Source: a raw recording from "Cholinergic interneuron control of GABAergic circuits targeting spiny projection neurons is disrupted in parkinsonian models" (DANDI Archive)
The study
The authors ask how striatal cholinergic interneurons, which release acetylcholine, act on GABAergic interneurons that regulate spiny projection neurons, and compare healthy mice with mouse models of Parkinson's disease.

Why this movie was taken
It is one of many repeated trials, made to compare electrically evoked acetylcholine release between control and Parkinson's-model mice. This one is from a male C57BL/6 Parkinson's-model mouse (mouse 2, slice 1, field 2, trial 2; keyword: dopamine depletion). A 280 µm sagittal slice of striatum was imaged live by two-photon microscopy (920 nm). The membrane sensor GRAB-ACh3.0 brightens when it binds extracellular acetylcholine. Left: fluorescence, fixed contrast. Right: dF/F against the 3 s before the pulse, from -20% (black) to +150% (white). The scanned disc is 50 µm across (0.13 µm per displayed pixel); black corners and central dot are unscanned. The clip runs 0 to 10.43 s, 204 frames, about 0.05 s apart. A single electrical pulse is logged at 4.95 s, from a bipolar electrode outside the field. Three-frame and spatial smoothing blur fast or small changes; fine flicker is photon noise. Motion and bleaching are uncorrected. The recording was not chosen for its content and may be uneventful.

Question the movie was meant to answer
Does the acetylcholine signal in this field change around the electrical pulse and, if so, when, where, by how much and for how long?

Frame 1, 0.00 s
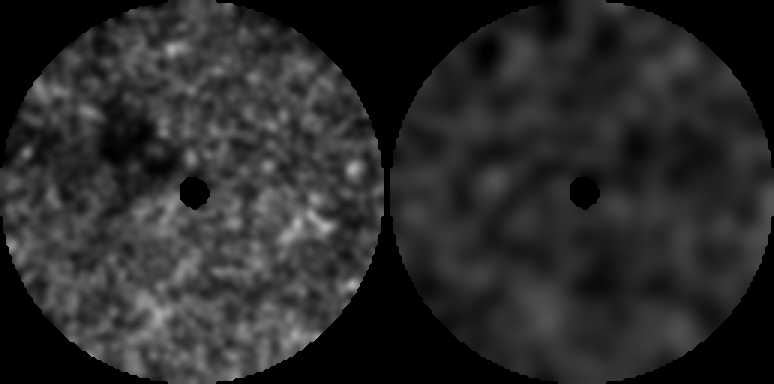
This patch of striatal neuropil is at rest, about five seconds before the pulse. Its sensor signal sits only about 7% above the reference, which is taken later, and the faint mottling on top looks like photon noise rather than local release. The GRAB-ACh3.0 membranes form a fine, dense mesh, as expected where axons, dendrites and spines are packed together. A sensor-poor gap, roughly 9 by 12 µm, beside the centre is probably an unlabelled cell body or a vessel, though a fibre bundle is possible.

Cholinergic interneurons make up only a percent or two of striatal neurons, but their axons branch so densely that many varicosities probably cross this field, unlabelled here. In other slice work these cells fire spontaneously, at about 3 to 10 Hz (PMC8878708), and acetylcholinesterase and diffusion clear what they release, so the resting fluorescence may include some tonic acetylcholine; a single frame cannot separate that from unbound sensor.

The pulse should excite cholinergic axons together and test how much they release and how quickly it is cleared. Dopamine normally restrains these interneurons through D2 receptors, while muscarinic autoreceptors limit their own release. Dopamine depletion should weaken the first brake; elsewhere it also weakens M4 autoreceptor signalling (PMC11578179) and slows spontaneous firing (PMC7380940), so its net effect on release cannot be predicted, and one trial without a control cannot show it.

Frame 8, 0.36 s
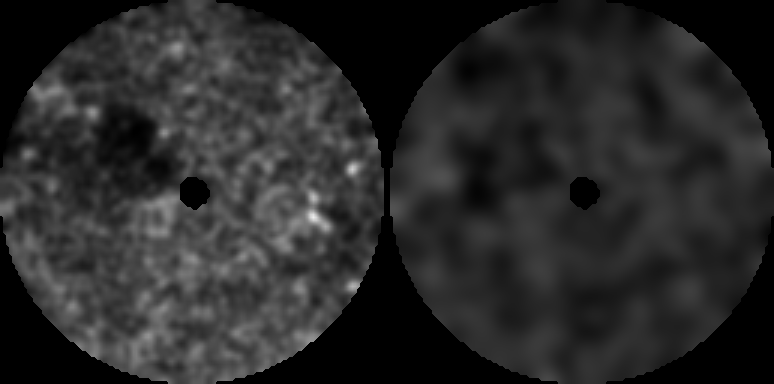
The cholinergic axons show no detectable release event over the first third of a second: dF/F stays about 5 to 7% above the later reference across the disc, and its weak patches shift between neighbouring frames instead of growing or spreading from one place. Any spontaneous release is therefore too small, too brief or too steady to stand out here. Steady tonic acetylcholine would be hidden anyway, because it is built into the reference.

The few brightest spots, including a short, kinked one well away from the sensor-poor gap, keep their places, so they are probably membranes rich in GRAB-ACh3.0, or bright debris, rather than sites of momentary release. The even offset over the whole disc is also unlike local release; bleaching that is still under way, or a slightly higher tonic level, could cause it. The darker dF/F patches near the gap are weak evidence for a local fall in acetylcholine, since little sensor there makes the ratio noisy and slight tissue movement could shift its edge.

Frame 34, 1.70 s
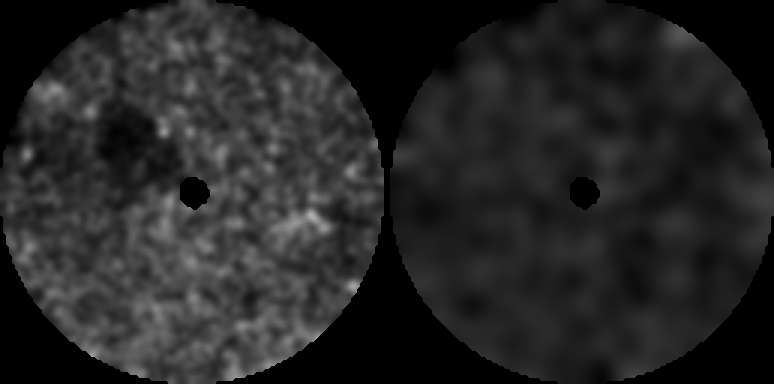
The cholinergic axons still produce no detectable rise in acetylcholine: through 1.70 s no patch lasts or spreads from one frame to the next. The dark patches beside the sensor-poor gap have not persisted in place either, which supports noise rather than a local fall in acetylcholine.

The whole disc is, however, slowly losing light, from about 7% above the reference at the start to about 3% now. The fall is smooth and similar at centre and rim. Other recordings of the series, including control mice, lose a few percent in the same opening seconds, so sensor bleaching or settling of the illumination is a better explanation than falling tonic acetylcholine. The pulse must therefore be judged against a gently sloping background.

In other slice recordings, cholinergic interneurons often fire a few spikes per second, so axons crossing this field may well have fired during this interval. If so, their unsynchronised release probably blends into a steady low level, or is cleared by acetylcholinesterase and diffusion before enough sensor binds it; the axons could also be quiet, and the sensor cannot tell these apart.

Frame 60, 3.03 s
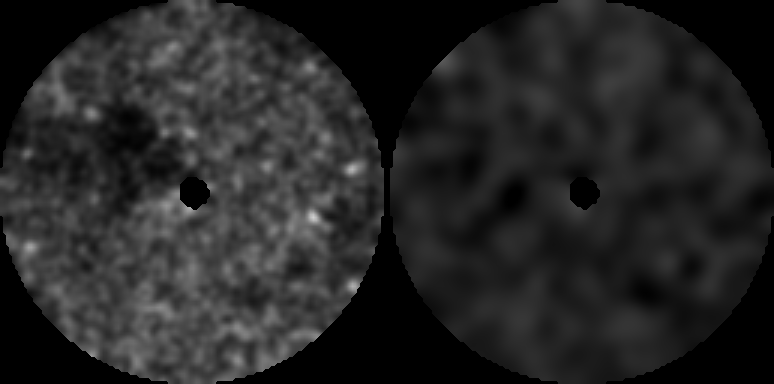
Acetylcholine in this patch remains at its resting level through 3.03 s, with no rise that spreads or that recurs across the field, so the cholinergic axons show no detectable coordinated release. From about 1.95 s these frames belong to the reference period itself, so a mean dF/F near zero is partly built in; the useful evidence is that no transient stands out from the flicker.

In the last two views, small dips in dF/F appear along the lower border of the sensor-poor gap and several micrometres below the kinked bright structure. The gap's border looks extended there, and the kinked structure shrinks to little more than a spot, so noise or a slight shift of the tissue in depth is more likely than a local drop in acetylcholine. A pause in interneuron firing would probably lower the signal across the whole neuropil, because their axons overlap so widely, and no such general fall is visible.

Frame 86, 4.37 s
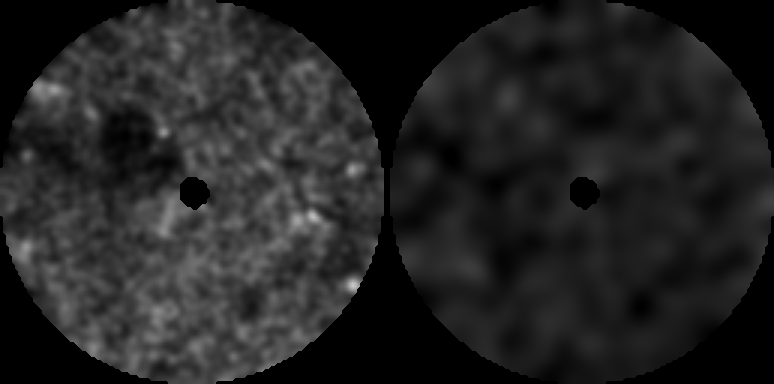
The cholinergic axons still release no detectable coordinated burst of acetylcholine: dF/F stays near zero through 4.37 s, about 0.6 s before the pulse. Faint bright patches near the sensor-poor gap at 3.90, 4.16 and 4.37 s lie in different places and none grows, as expected from photon noise where there is little sensor. Release from a single varicosity could be hidden in that flicker, so this shows only that no large or widespread release occurred.

The dips seen at 3.03 s did not last, and the kinked structure regained its shape by 3.24 s while the gap's border became compact again. That quick recovery favours noise or a brief shift of the tissue over a lasting change in acetylcholine or in the membranes. The axons thus approach the pulse with no visible recent release event to have drawn down their vesicles or engaged their muscarinic autoreceptors, although ongoing tonic release could still be doing both unseen.

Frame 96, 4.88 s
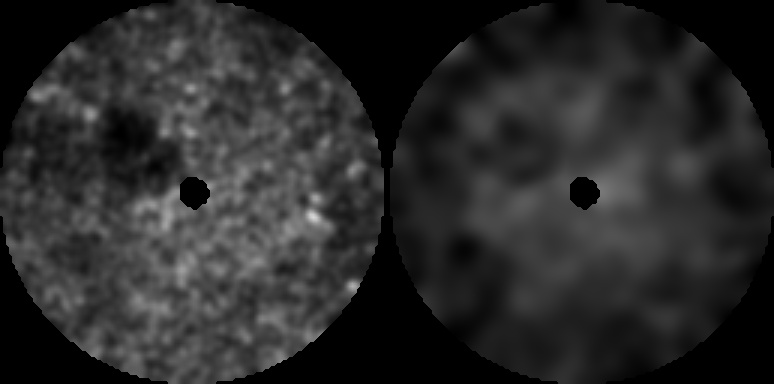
The cholinergic axons have begun a coordinated release of acetylcholine. dF/F is flat through 4.78 s, then by 4.88 s rises to about +25 to +30% within 10 µm of the centre, fading to zero toward the rim, far beyond the earlier flicker. The gap and bright structures hold their places, so tissue movement is an unlikely cause. The gap itself brightens less, as expected where little sensor is present.

The rise nominally precedes the 4.95 s pulse, but three-frame smoothing pulls a quarter of the next frame's light backwards in time, which is enough to explain it. Other recordings of the series, from control and Parkinson's-model mice, begin to rise in this same frame, so the release is locked to the pulse and a chance spontaneous burst is very unlikely. The centre-to-rim gradient also recurs in them. If the scan is a spiral, the weak rim was sampled before the pulse; the pattern is not evidence that acetylcholine spreads outward from the centre.

The pulse probably fires many cholinergic axons directly, and calcium entry at their varicosities would release vesicles within milliseconds.

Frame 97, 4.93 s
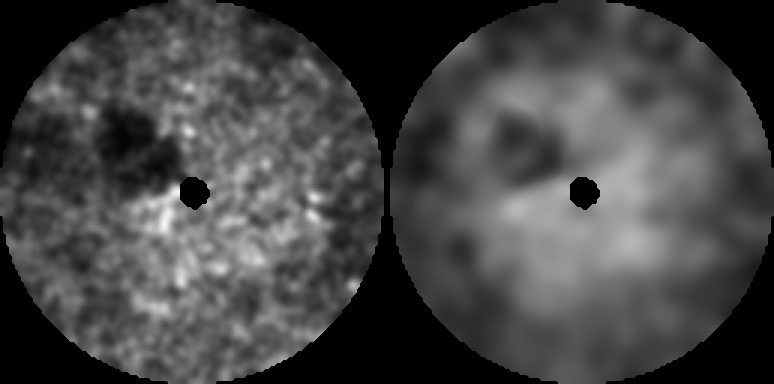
The cholinergic axons have now released enough acetylcholine to raise the sensor signal across nearly the whole patch: dF/F within 10 µm of the centre climbs in one frame from about +25 to +30% to about +80%. It rises on all sides of the centre together, as expected if one pulse fires many overlapping axons and their acetylcholine pools between varicosities. The frame label still falls just before 4.95 s, but the frame takes about 0.05 s to scan and the smoothing window reaches past it, so evoked release remains the best reading.

The sensor-poor gap reaches only about +10 to +20% and now stands out sharply. Its little light probably comes largely from background that does not respond to acetylcholine, which fits an unlabelled cell body or vessel. The slightly brighter patches below and beside it may reflect denser release sites or noise.

The rim lags at about +15 to +25%. If the rim is sampled earlier in each frame, much of it was scanned before the pulse arrived. Other recordings of the series show the same lag, so scan order explains it better than acetylcholine spreading outward.

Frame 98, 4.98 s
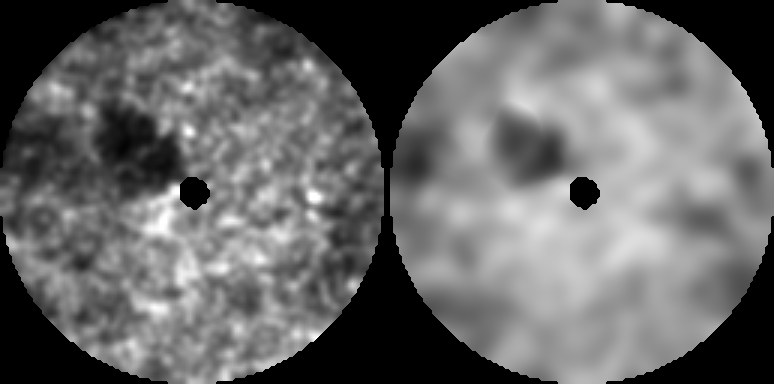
Acetylcholine is now raised across essentially the whole patch, and the sensor response is nearing a plateau in the inner neuropil. There, dF/F gains another 20 to 35 points, to about +100%, while the rim jumps from about +20% to about +70%. The rim catching up within one frame fits a scan that visits it earlier in each frame, plus smoothing. Outward diffusion would be expected to vary with where the release sites lie, yet the rise is delayed evenly around the disc.

The slowing rise suggests that the cholinergic axons released most of their acetylcholine in one brief, synchronised burst. Sensor binding, which in other work takes tens of milliseconds or more, may account for much of the remaining climb, so the light need not mean continued release.

The sensor-poor gap reaches only about +15 to +40%, probably partly spill-over from its neighbours through spatial smoothing. A dim patch at the rim on the gap's side also lags, and since baseline fluorescence there is about half that of the neuropil, sparse sensor explains it better than absent release. Smaller dips elsewhere may be noise, although one sits on the kinked bright structure.

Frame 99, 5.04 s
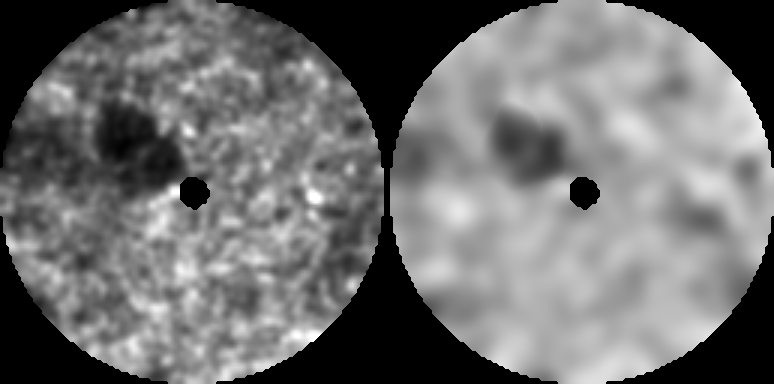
Acetylcholine signal has reached its peak for the patch as a whole, about +90%, some 0.1 s after the pulse. The inner neuropil holds at roughly +85 to +100%, slightly below its last level, while the rim climbs from about +70% to about +80 to +105%. With the rim now level with the centre, its lag looks like scan timing and smoothing rather than a difference in release. The dim patch at the rim on the gap's side also rises, to about +45 to +65%, so acetylcholine probably reached it too.

The stalled inner rise fits one synchronised burst from the cholinergic axons, with sensor binding now roughly balanced by unbinding as acetylcholine is cleared. Sensor saturation is another possibility.

The gap stays well below the neuropil, near +20 to +40%. Some of the small dim spots coincide with the stable bright structures: the core of the kinked one reaches only about +50%, and a bright spot near the far rim about +60%. Even the absolute light they gain is about half that of the neuropil, so much of their glow probably comes from material that does not respond to acetylcholine, rather than from membrane beside less active axons.

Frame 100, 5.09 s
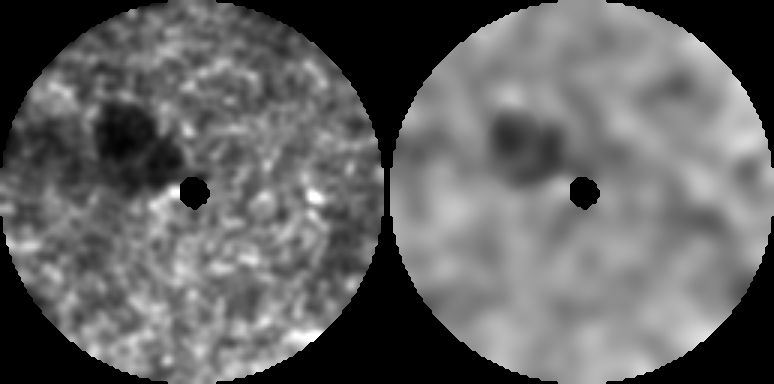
Acetylcholine signal has begun to fall about 0.14 s after the pulse, so clearance now outpaces any continuing release. The inner neuropil drops from about +85 to +100% to roughly +65 to +80%, dimming broadly rather than from one edge. Acetylcholinesterase and dilution by diffusion probably both lower free acetylcholine: blocking the enzyme prolongs GRAB-ACh signals in striatal slices (PMC13449880), while a model of striatal release gives diffusion the larger part close to release sites (PMC8878708). Sensor unbinding and smoothing must slow the visible slope to some extent. The prompt decline argues against prolonged, deep sensor saturation, although a brief ceiling at the peak remains possible.

The rim stays higher, near +70 to +95%, so it trails the centre on the way down as it did on the way up. A rim sampled earlier in each frame would do this, because its light is a few hundredths of a second behind the centre's; acetylcholine diffusing outward is not needed.

The gap eases to about +20 to +35%. The small dim spots on the kinked structure's core and on the bright spot near the far rim persist.

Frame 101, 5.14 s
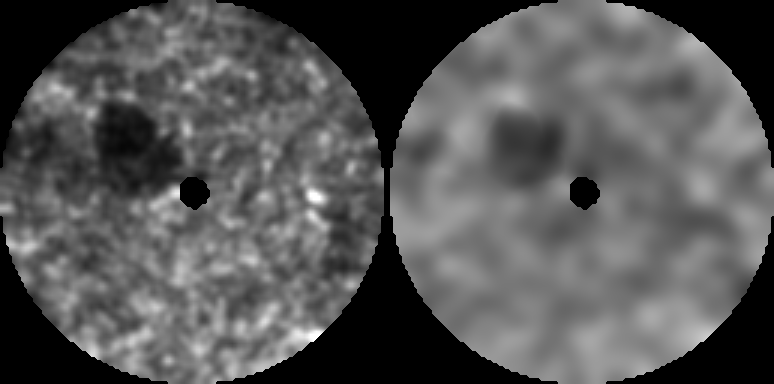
Acetylcholine signal keeps falling, showing that clearance still outpaces any further release. The inner neuropil drops from about +65 to +80% to roughly +45 to +60%, so at the centre about half the peak response is gone within 0.2 s of the pulse. The fall is again broad, as expected if acetylcholinesterase and diffusion act throughout the tissue. No second rise suggests another synchronised burst from the cholinergic axons. The rim lags at about +55 to +75%, and the gap eases to about +15 to +25%.

A small patch just beside the core of the kinked bright structure remains near +80%, above its surroundings, and the arm of the structure next to it has roughly doubled in brightness. That arm is therefore probably sensor-rich membrane facing released acetylcholine. The structure's brighter core stays near +40%, below its surroundings, so its light comes at least partly from unresponsive material.

The dim spot toward the rim across from the gap also persists, near +45%. It lies on a bright point that was present before the pulse, so unresponsive background explains it better than sparse sensor or less release.

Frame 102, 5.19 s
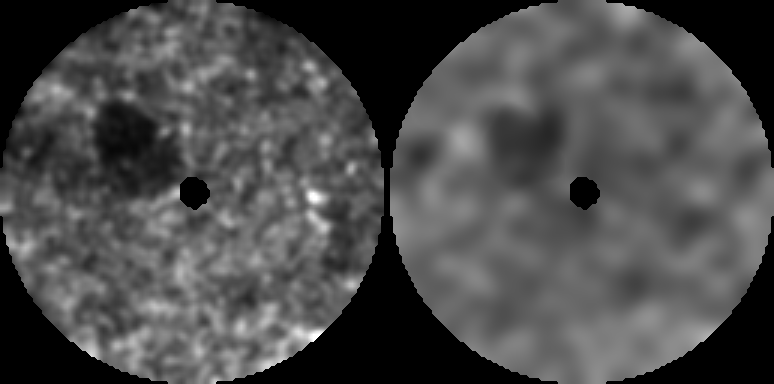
Acetylcholine signal continues to fall across the whole patch, but in smaller steps. The inner neuropil drops from about +45 to +60% to roughly +35 to +50%, after losing some 17 points in the previous frame. A fall that slows as it nears baseline fits free acetylcholine being cleared by acetylcholinesterase and diffusion while bound sensor lets go of its transmitter. Low residual release or acetylcholine diffusing in from nearby tissue could also slow the tail, and the sensor cannot separate these.

The rim still trails at about +45 to +60%, consistent with its timing offset, while the gap eases to roughly +15 to +25%.

The patch beside the kinked structure stays near +65%, again above its surroundings, while the structure's core is near +30% and the bright point near the far rim is also near +30%. Both low spots sit on light that was there before the pulse, so they do not establish faster local clearance.

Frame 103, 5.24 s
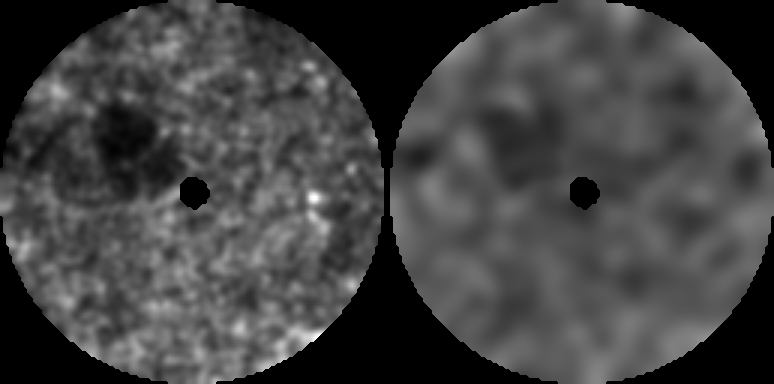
Acetylcholine signal keeps decaying toward baseline about 0.3 s after the pulse, with no sign that the cholinergic axons have released a second burst. The inner neuropil falls from about +35 to +50% to roughly +25 to +40%, and the rim still trails at about +35 to +50%. Since the decline began, each frame has removed roughly a fifth of the remaining response, a little more in the last steps. That near-exponential course, with a time constant around 0.2 s, needs no residual release or inward diffusion to explain its shrinking steps, though neither is excluded.

Sensor unbinding may set much of this slope, but it cannot be the whole story for this preparation: in other fields of the series the same sensor takes from 0.2 to 0.8 s to decay, so release or clearance must differ between fields. This field is among the fastest, which points to efficient clearance here.

The sensor-poor gap eases to about +10 to +15%, and its contrast with the neuropil is fading as its neighbours dim. The patch at the rim on its side is down to about +10 to +20%. Fluorescence there and just beside the gap is low, so weak sensor, noise or a slight depth shift explains this better than faster local clearance.

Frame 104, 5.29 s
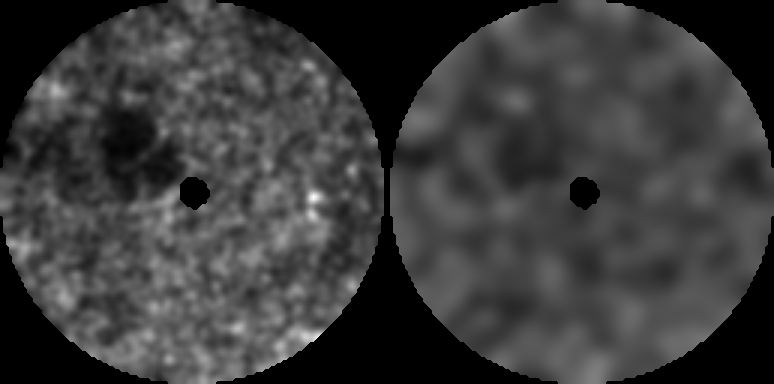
Acetylcholine signal is still decaying about 0.35 s after the pulse, but by smaller steps, so the evoked response is now in its tail. The inner neuropil eases from about +25 to +40% to roughly +20 to +30%, about a quarter of its peak, while the rim trails at about +25 to +40%. The fall is again broad, with no rebound to suggest that the cholinergic axons fired together again. Free acetylcholine may already be well below its peak, with unbinding from the sensor carrying much of what remains.

The patch beside the kinked structure's core stays near +40%, above its surroundings, which again favours responsive, sensor-rich membrane there; the core itself is near +20%. The dim spot near the rim across from the gap also keeps its place, near +5%, beyond what shared smoothing with the peak can explain. Since it coincides with a steady bright point, unresponsive light there is likelier than faster clearance.

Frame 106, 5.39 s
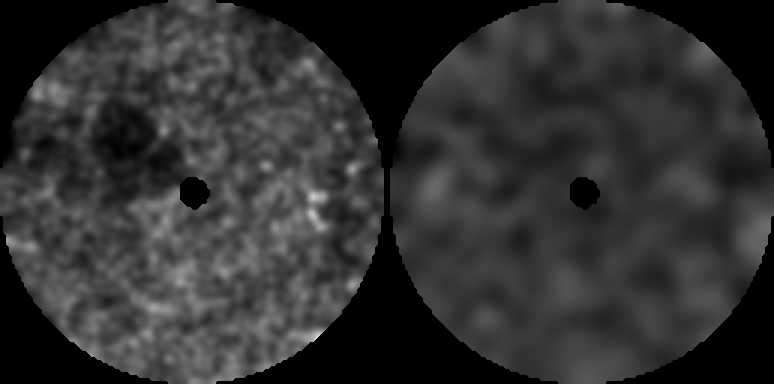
Acetylcholine signal is close to its resting level about 0.45 s after the pulse, with only a small residue left. The inner neuropil eases from about +20 to +30% to roughly +10 to +18%, as the time constant of about 0.2 s predicts. The cholinergic axons show no second burst, and no slow component stands out, so acetylcholinesterase and diffusion have probably cleared most of the evoked transmitter while the last sensor unbinds.

The sensor-poor gap has almost merged with its surroundings in dF/F, as expected once neither side has much response left. Most of the rim's lag has also faded, as a fixed timing offset predicts when the decay slows.

The dim spot near the rim across from the gap is now just below zero. Small bright patches at the far rim and on the outer side of the gap reach about +45%. The far-rim patch brightens abruptly in this frame, as noise would. The one beside the gap is weaker evidence for noise, because it has run above its neighbours since 5.14 s, but it falls along with them and may simply be a spot where the sensor responds strongly.

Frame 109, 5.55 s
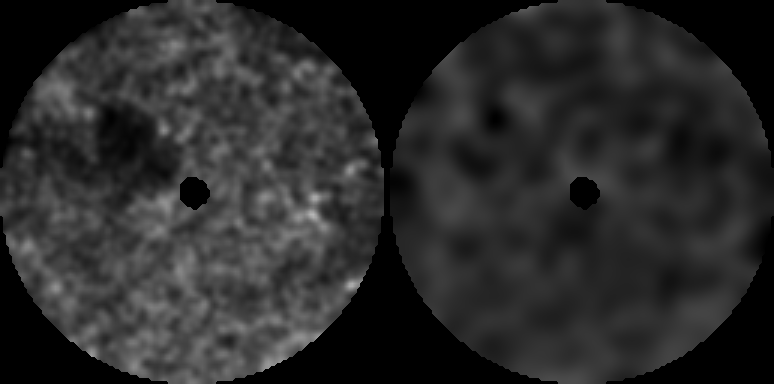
Acetylcholine signal has now nearly returned to its resting level about 0.6 s after the pulse. The neuropil eases from roughly +5 to +20% to about 0 to +15%, with the fall spread across the disc and smaller than much of the local flicker. Acetylcholinesterase has probably kept pace with any remaining release while the last sensor unbinds, and the cholinergic axons show no second synchronised burst.

The bright patch at the far rim fades by 5.50 s and its place is dark by 5.55 s, which supports the earlier reading of noise or a tissue shift over lingering release. New dips along the gap's outer border and in the neuropil toward the far rim are equally weak evidence; the gap's outline has changed again.

In other work, cholinergic interneurons can pause after synchronous activation, which might pull the whole patch below baseline. No such general undershoot is visible yet, although the sensor's tail could hide a small one.

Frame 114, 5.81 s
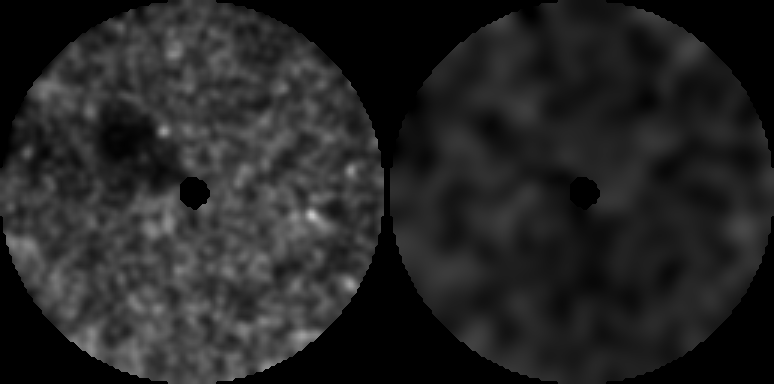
Acetylcholine signal has settled back to about its resting level some 0.85 s after the pulse. The last faint excess across the neuropil, about +7% on average at 5.55 s, fades to about +1%, no larger than the local flicker. The cholinergic axons therefore gave one synchronised release with no detectable second burst. A single time constant of about 0.2 s describes the whole fall down to this point, so no slow tail of residual release is needed.

The neuropil still shows no general undershoot: its signal has not fallen below its level just before the pulse. A firing pause by the interneurons, or autoreceptor suppression of their release, could be under way unseen if tonic acetylcholine contributes little to the resting signal.

The dip at the gap's outer border lasts to about 5.70 s, then fades; with so little sensor there, noise or a slight tissue shift explains it better than local clearance. Other dips and bright patches change place.

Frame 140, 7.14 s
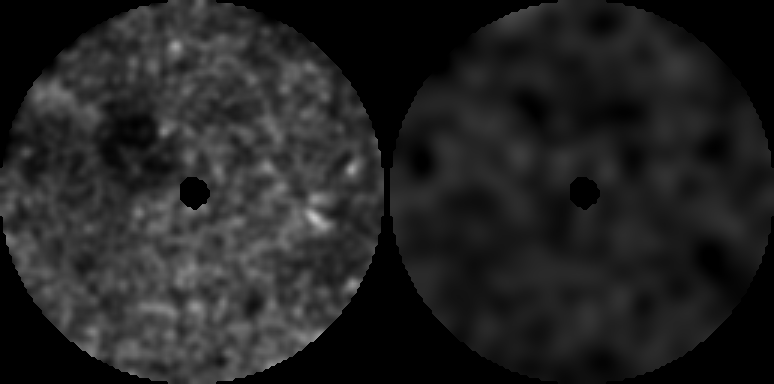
Acetylcholine in this patch stays at about its resting level from 5.81 to 7.14 s, so the evoked response was essentially over within a second of the pulse. dF/F across the neuropil hovers around zero, perhaps a few percent below at times. The cholinergic axons show no second synchronised burst, and any rebound firing after a pause was too weak or too scattered to register.

A general undershoot is still not convincing. In other work, pauses in these interneurons last a few hundred milliseconds, so one could have come and gone unseen if tonic acetylcholine adds little to the sensor signal. Small dips recur in the dim area outside the sensor-poor gap, at 6.01, 6.27 and 7.14 s, but they shift position between views and lie where sparse sensor makes the ratio noisy, so they do not show local loss of acetylcholine.

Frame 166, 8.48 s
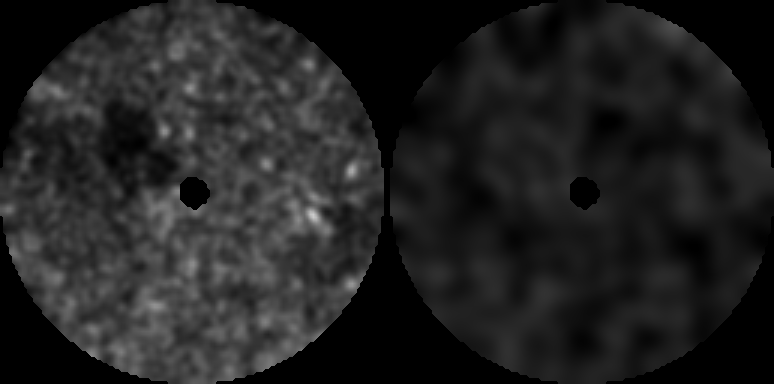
Acetylcholine in this patch stays near its resting level from 7.14 to 8.48 s, up to about 3.5 s after the pulse, with no delayed release and no second synchronised burst from the cholinergic axons. dF/F across the neuropil sits about 1 to 3% below the reference, which is no lower than it was just before the pulse. This looks like the slow loss of light that was already under way at rest, so bleaching is the simplest cause; a slightly lower tonic acetylcholine level is possible, but a firing pause of a few hundred milliseconds would not be expected to last this long.

Dips beside the sensor-poor gap at 7.81 and 8.02 s change shape and largely fade by 8.27 s, so noise where sensor is sparse explains them better than local clearance. The kinked structure looks weaker at 7.81 s and fuller by 8.02 s, within its usual flicker. A flat signal does not show that the axons' vesicles or autoreceptors have recovered; only a second pulse could test that.

